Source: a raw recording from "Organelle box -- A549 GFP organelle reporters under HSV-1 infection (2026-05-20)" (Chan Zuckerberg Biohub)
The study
Live A549 human lung adenocarcinoma cells, each well carrying one GFP-tagged organelle marker, were left uninfected or given mCherry-tagged herpes simplex virus 1 at MOI 3 and filmed on a spinning-disk confocal.

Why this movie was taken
It is one of 9 uninfected control fields (well A3) for the LAMP1 marker; 15 fields of another well (B3) were infected. The collection allows organelles to be compared with and without infection. Fields of one well may overlap and are not independent replicates. Four panels show one field: top left, GFP-LAMP1 (lysosome marker), a maximum projection that may not span the cells' whole depth; top right, label-free phase, one plane; bottom left, the virus's mCherry channel, one plane, no virus having been given here; bottom right, Hoechst (DNA), one plane. There are 8 frames, at 0 to 21 h in 3 h steps, counted from virus addition to the infected wells. Scale 0.349 µm per pixel. Fluorescence is shown with gamma 0.7 and fixed contrast; the brightest parts can saturate. Bleaching, drift and focus are uncorrected, and cells can move, divide or detach unseen between frames.

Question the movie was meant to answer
Without virus, what do the LAMP1 signal, cell shape and number, nuclei and mCherry channel look like over 21 h, and does anything change?

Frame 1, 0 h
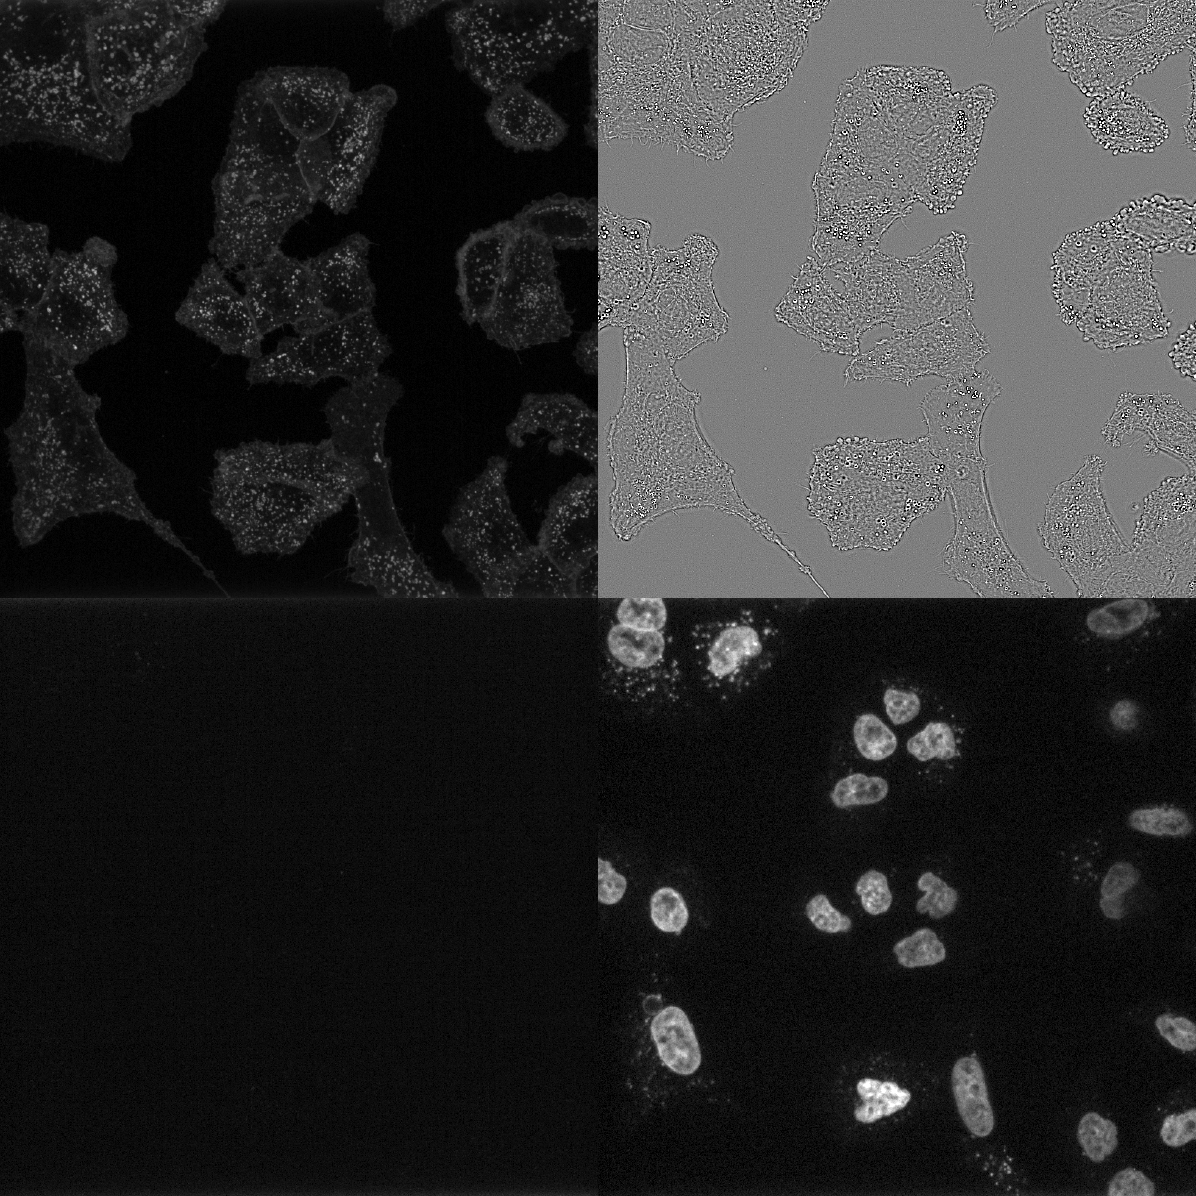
These A549 cells are lung adenocarcinoma epithelial cells that adhere, crawl and divide. LAMP1 is a heavily glycosylated protein of the late endosome and lysosome membrane. It travels from the Golgi either directly or by way of the cell surface, so GFP-LAMP1 reports the degradative compartment plus a smaller pool at the plasma membrane. HSV-1 can remodel trafficking, round cells up and reorganise nuclei; this field, given no virus, shows what growth, time and repeated imaging do on their own.

At 0 h the cells are spread and healthy-looking, in small islands that cover about half of the substrate. LAMP1 marks many separate puncta scattered through the cytoplasm, and fainter signal along cell borders and fine edge protrusions fits the surface pool. One long cell is nearly free of puncta over its nucleus and holds them toward one end. About two dozen nuclei are in view, with textured interphase chromatin and no clear mitotic figures; several are lobed or indented, common in this aneuploid line. Some cells also carry Hoechst specks outside the nucleus. These sit on LAMP1 puncta, so they are probably dye trapped in endolysosomes, or DNA being degraded there. The mCherry channel is dark apart from a few very faint specks, the strongest in an upper-left cell rich in Hoechst specks; with no virus given, probably autofluorescence.

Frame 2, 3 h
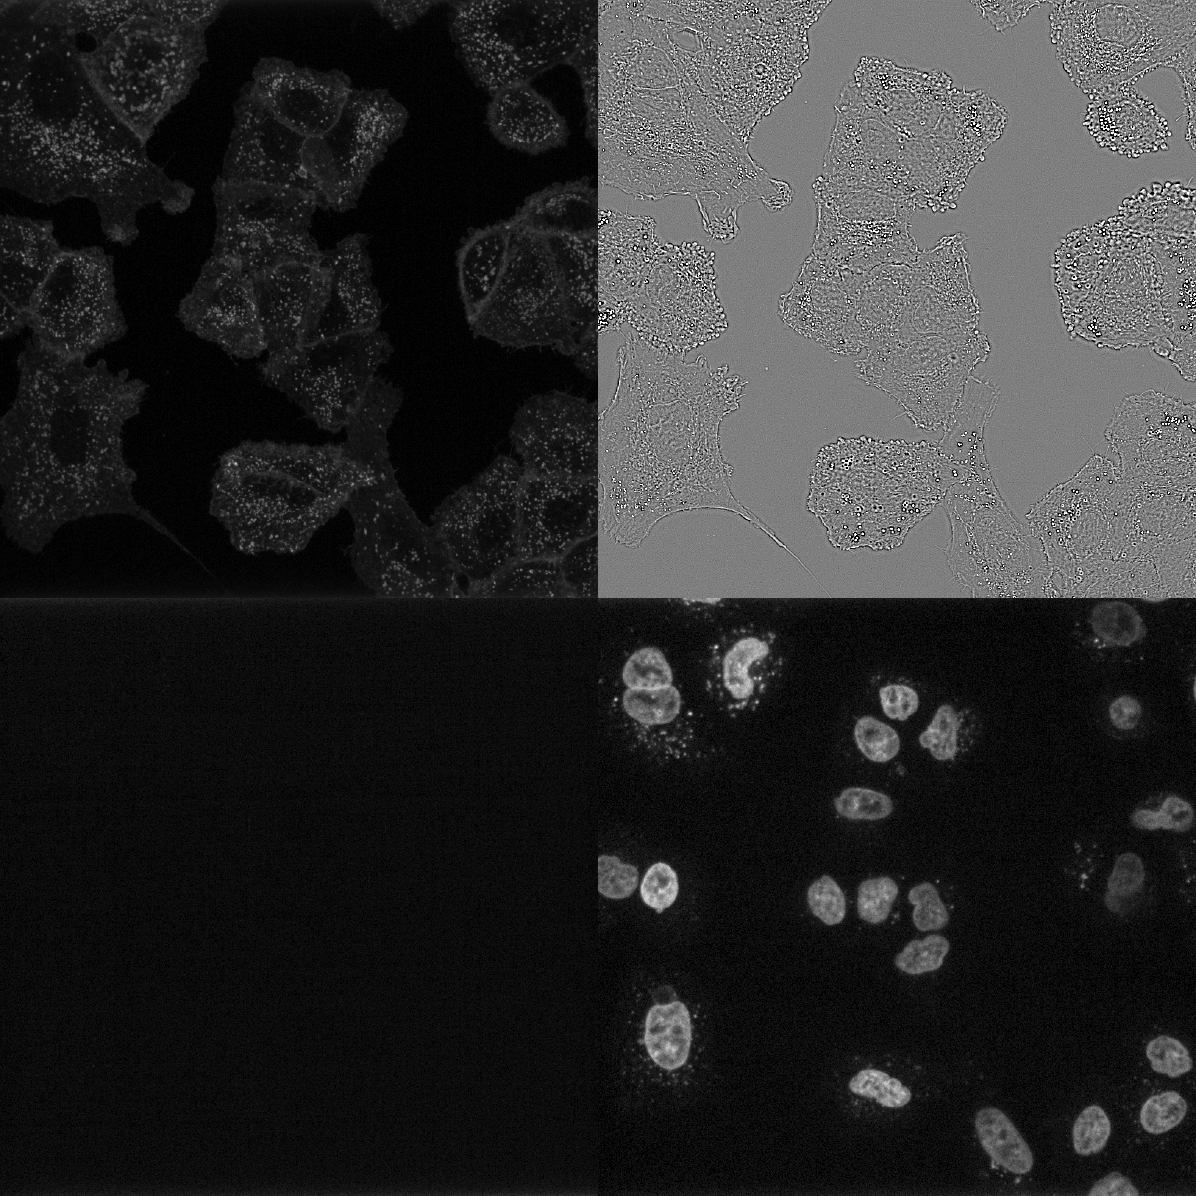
Without virus, the cells mostly crawl and tighten their contacts. In the central island they have spread into the small gaps that separated them, and the lower-right cells have closed up and met the long cell, probably through actin-driven lamellipodia followed by cadherin junction formation. The large upper-left cell pushes blunt lobes onto bare substrate while its touching nuclei shift about 20 µm the same way together, consistent with one binucleate cell. The long cell's nucleus has moved about 19 µm, roughly two thirds of its own length, toward the end that held the puncta. The puncta still lie mostly on that side of it, so this cell keeps its lopsided lysosome distribution while its nucleus moves, as expected if nucleus and lysosomes are both held in a lasting front-rear polarity.

LAMP1 remains in many discrete puncta around nuclei, with surface signal along borders, so the endolysosomal system looks intact. Several nuclei changed outline, one becoming deeply C-shaped, probably through cytoskeletal forces or rotation. Perinuclear Hoechst specks persist. No mitosis or cell loss is evident, and mCherry stays at background.

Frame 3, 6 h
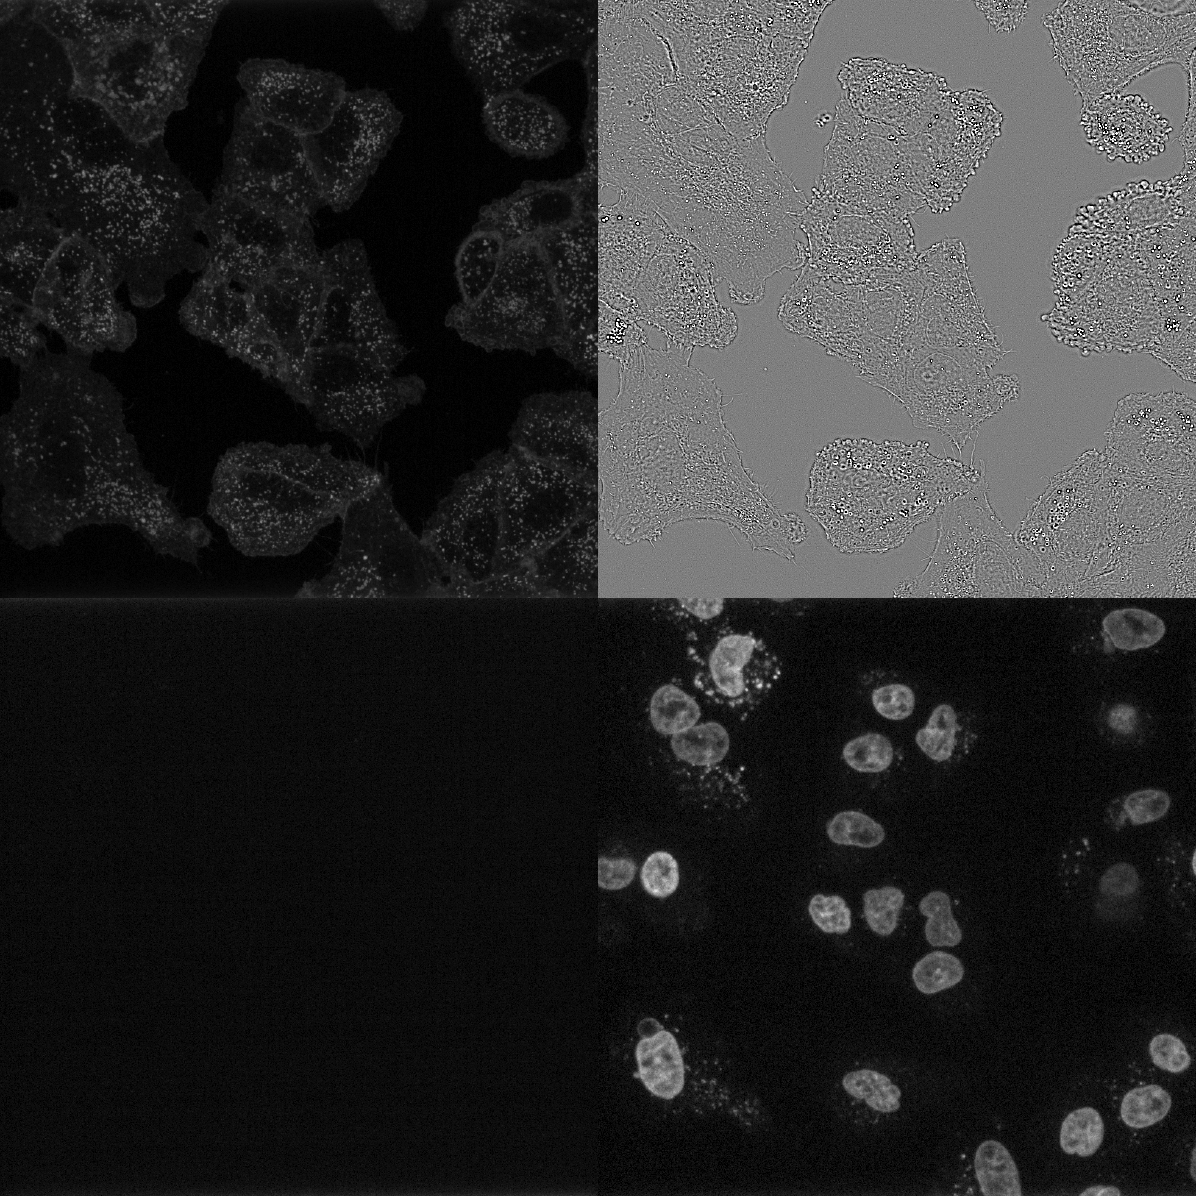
The uninfected cells are still migrating, and their endolysosomes are redistributing along with them. The binucleate cell has advanced as a broad sheet across the gap to reach the central island. Its two nuclei have moved about 19 µm forward while pivoting around each other by about 30 degrees, which strengthens the one-cell reading. The lower-left cell has replaced its thin process with a wide protrusion, while the long cell has let go of the island, leaving fine strands that are probably retraction fibres.

In both advancing cells, LAMP1 puncta lie massed between nucleus and front, newly so in the lower-left cell, probably carried by microtubule motors as the cell polarises. Hoechst specks occupy the same puncta, which favours dye in endolysosomes over debris. The cell with the C-shaped nucleus behaves differently: its LAMP1 puncta have lost about 40% of their contrast while the haze between them stays nearly unchanged, so LAMP1 is now less concentrated in discrete bodies. Its Hoechst specks are brighter and more clumped. A change in lysosome size, clustering or membrane traffic in this one cell would fit; focus shift is less likely to explain the LAMP1 change, which is projected.

Nuclei keep interphase texture, with no clear mitosis or loss, and mCherry stays at background. So lysosome repositioning and nuclear reshaping can occur here without virus.

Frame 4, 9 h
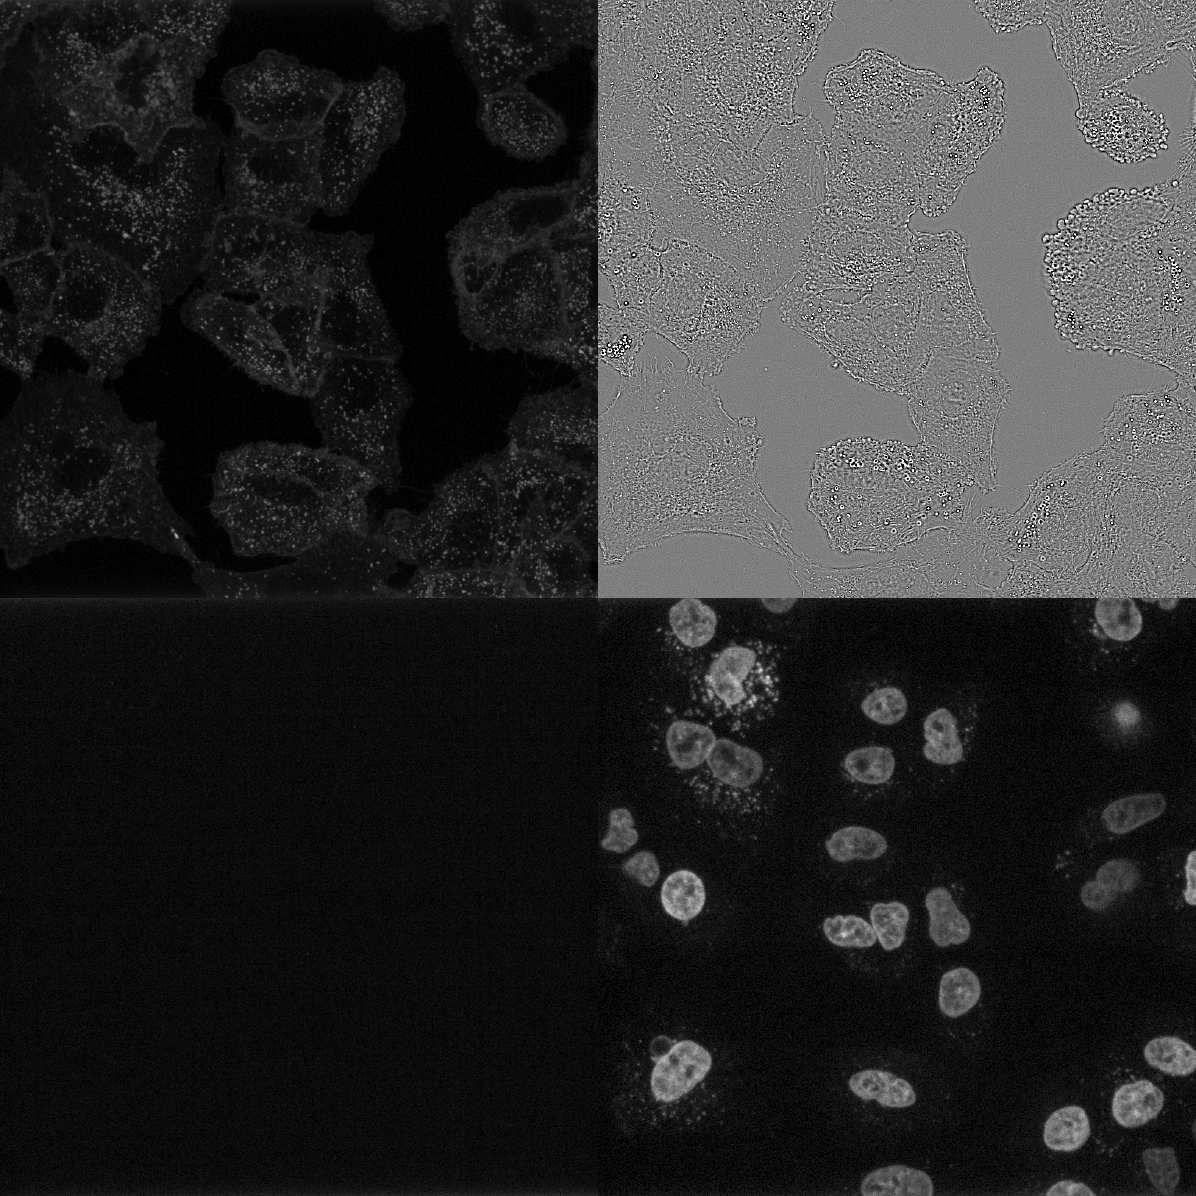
The uninfected cells are still changing polarity, and their endolysosomes follow. The lower-left cell has narrowed its wide protrusion to a thin strand and spread around its nucleus. Most of its LAMP1 puncta and Hoechst specks have left the old front for the perinuclear cytoplasm, so forward clustering there was transient. The long cell, now stretched crosswise, appears to have moved about 30 µm to meet that strand. The binucleate cell now abuts the island along a broad edge, with its nuclei still touching, and an island cell has extended into space the long cell vacated.

At the left edge, two small, irregular nuclei now lie where one was visible. A division between frames is possible, but a neighbour entering the field would look the same. The lower-left nucleus has turned by roughly 55 degrees while its small dim satellite stayed on the same side of it, so the satellite is more likely a separate micronucleus than a bleb fixed to the nuclear surface. Specks around the folded, formerly C-shaped nucleus crowd into its notch but are individually dimmer than at 6 h, so continued dye accumulation is not shown; that cell's LAMP1 stays hazy. Elsewhere LAMP1 is punctate, mCherry is at background, and there is no clear cell loss.

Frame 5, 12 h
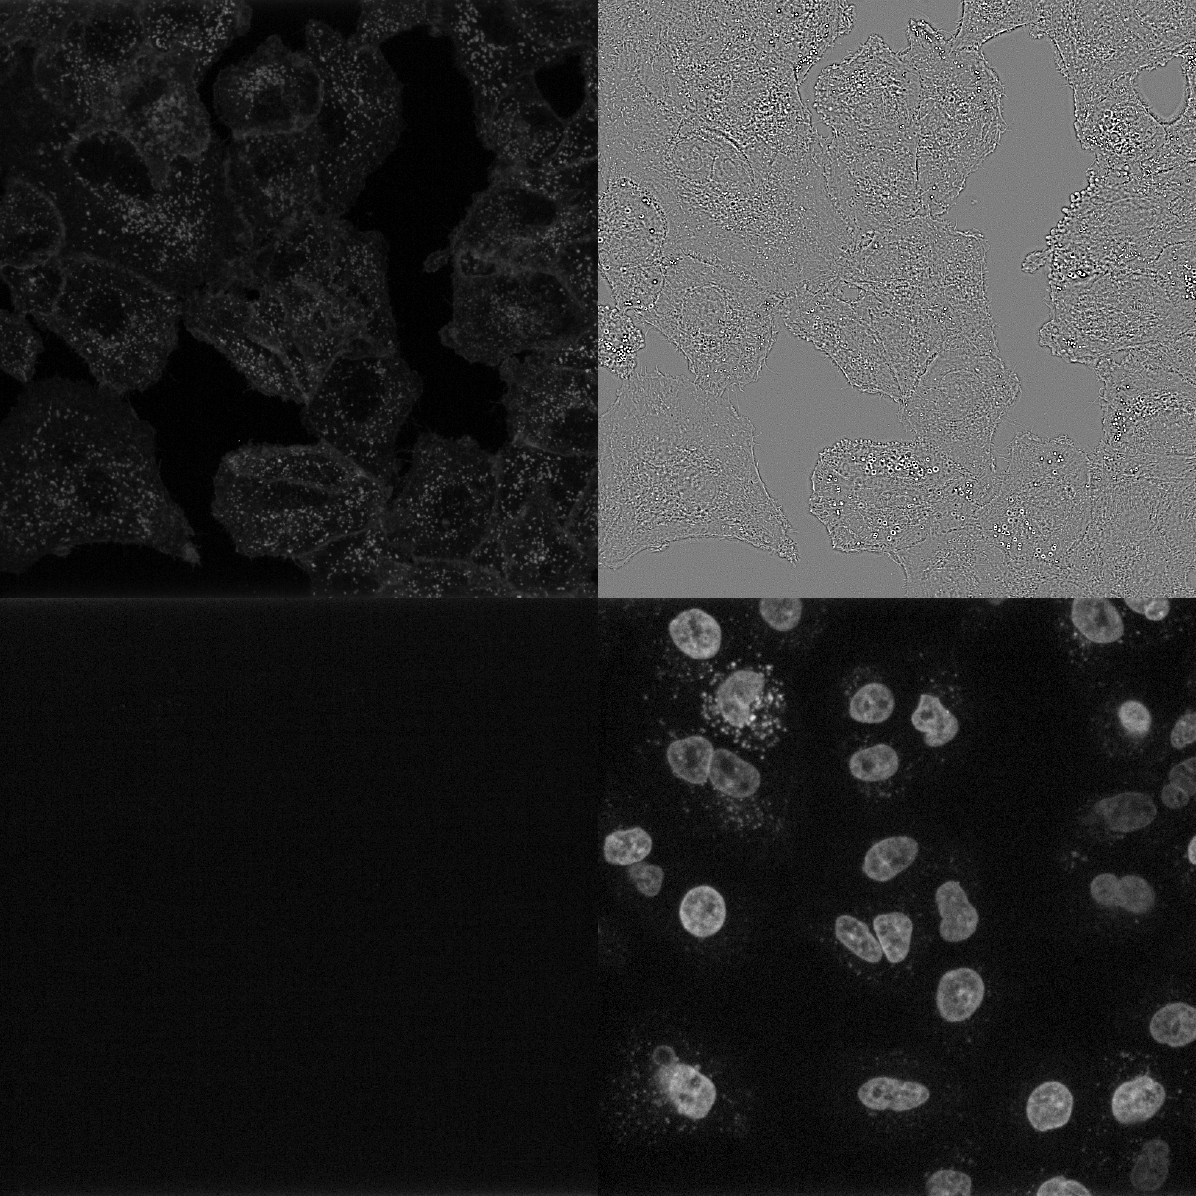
The uninfected cells are now joining their islands, so separate clusters are becoming a more continuous epithelial sheet that covers about three quarters of the field. On the right, cells have closed most of the space between the upper and middle groups, leaving one small enclosed hole, and the middle group now meets the lower one. Two or so extra nuclei at that edge fit migration into the field better than division. The small cell there has a sharper nucleus, probably because it flattened into the focal plane. The lowest nucleus of the central island and the round one to its left have grown from about 200 µm² at 0 h to roughly 260-280 µm², as nuclei do when cells grow and copy their DNA, although flattening could contribute.

The binucleate cell has nearly stopped, its nuclei shifting about 5 µm, as expected if neighbour contact inhibits locomotion; its LAMP1 puncta still cluster on the island side. The long cell has let go of the lower-left cell and retreated toward the lower-right group.

In the cell with the folded nucleus, Hoechst specks cluster in the notch, possibly near the centrosome, without clearly accumulating, and its LAMP1 stays hazy with a clump there. Elsewhere LAMP1 stays punctate; mCherry is at background, without clear mitosis or loss.

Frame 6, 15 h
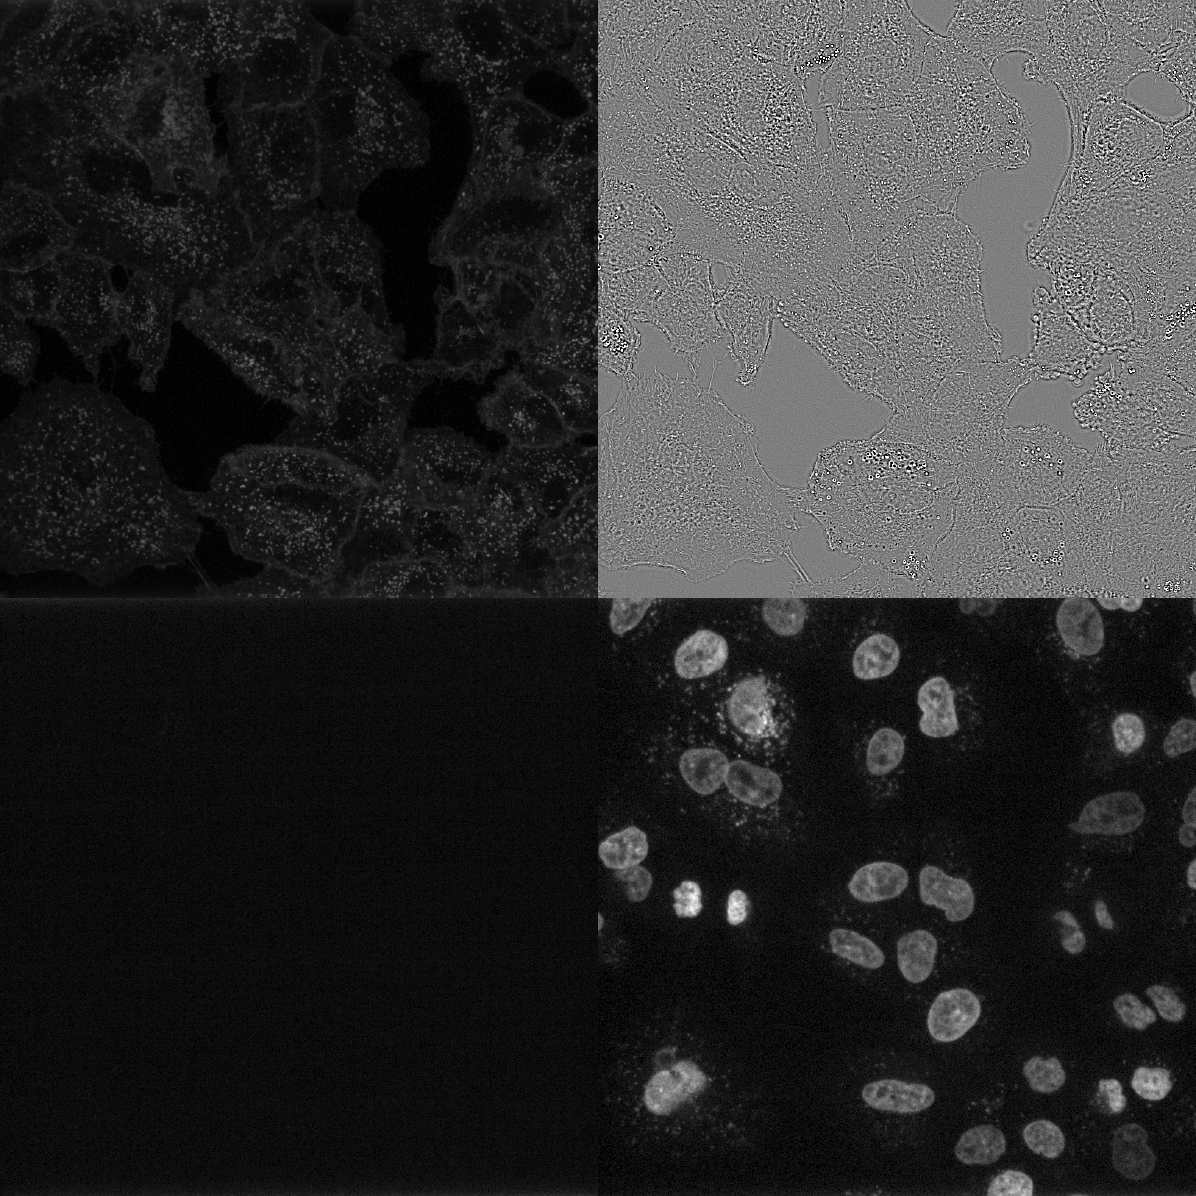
Cell division now adds to migration in filling the uninfected sheet. Left of the central island, a cell with one large round nucleus has become two narrow cells with small, bright, still compact chromatin masses, the first clear mitosis here; the daughters are probably in telophase or very early G1. LAMP1 puncta lie in both, as expected when endolysosomes are shared out at cytokinesis, and fine strands nearby are probably retraction fibres left by rounding.

Along the lower right, three single nuclei appear to have been replaced by pairs of smaller ones, one pair still bright and compact, so further divisions are likely, though crawling neighbours make the pairings less certain. Farther up, the single cell with a bilobed nucleus has given way to two cells with LAMP1-marked borders between them, each holding a small compact nucleus, one of them irregular. That arrangement makes division far likelier than fragmentation or focus.

The central island has bridged to the right-hand cells, and the lower-left cell touches its neighbour, further enclosing the gaps. The cell with the folded nucleus keeps its hazy, notch-centred LAMP1; elsewhere LAMP1 stays punctate, and mCherry stays near background, so mitotic rounding and nuclear condensation here need no virus.

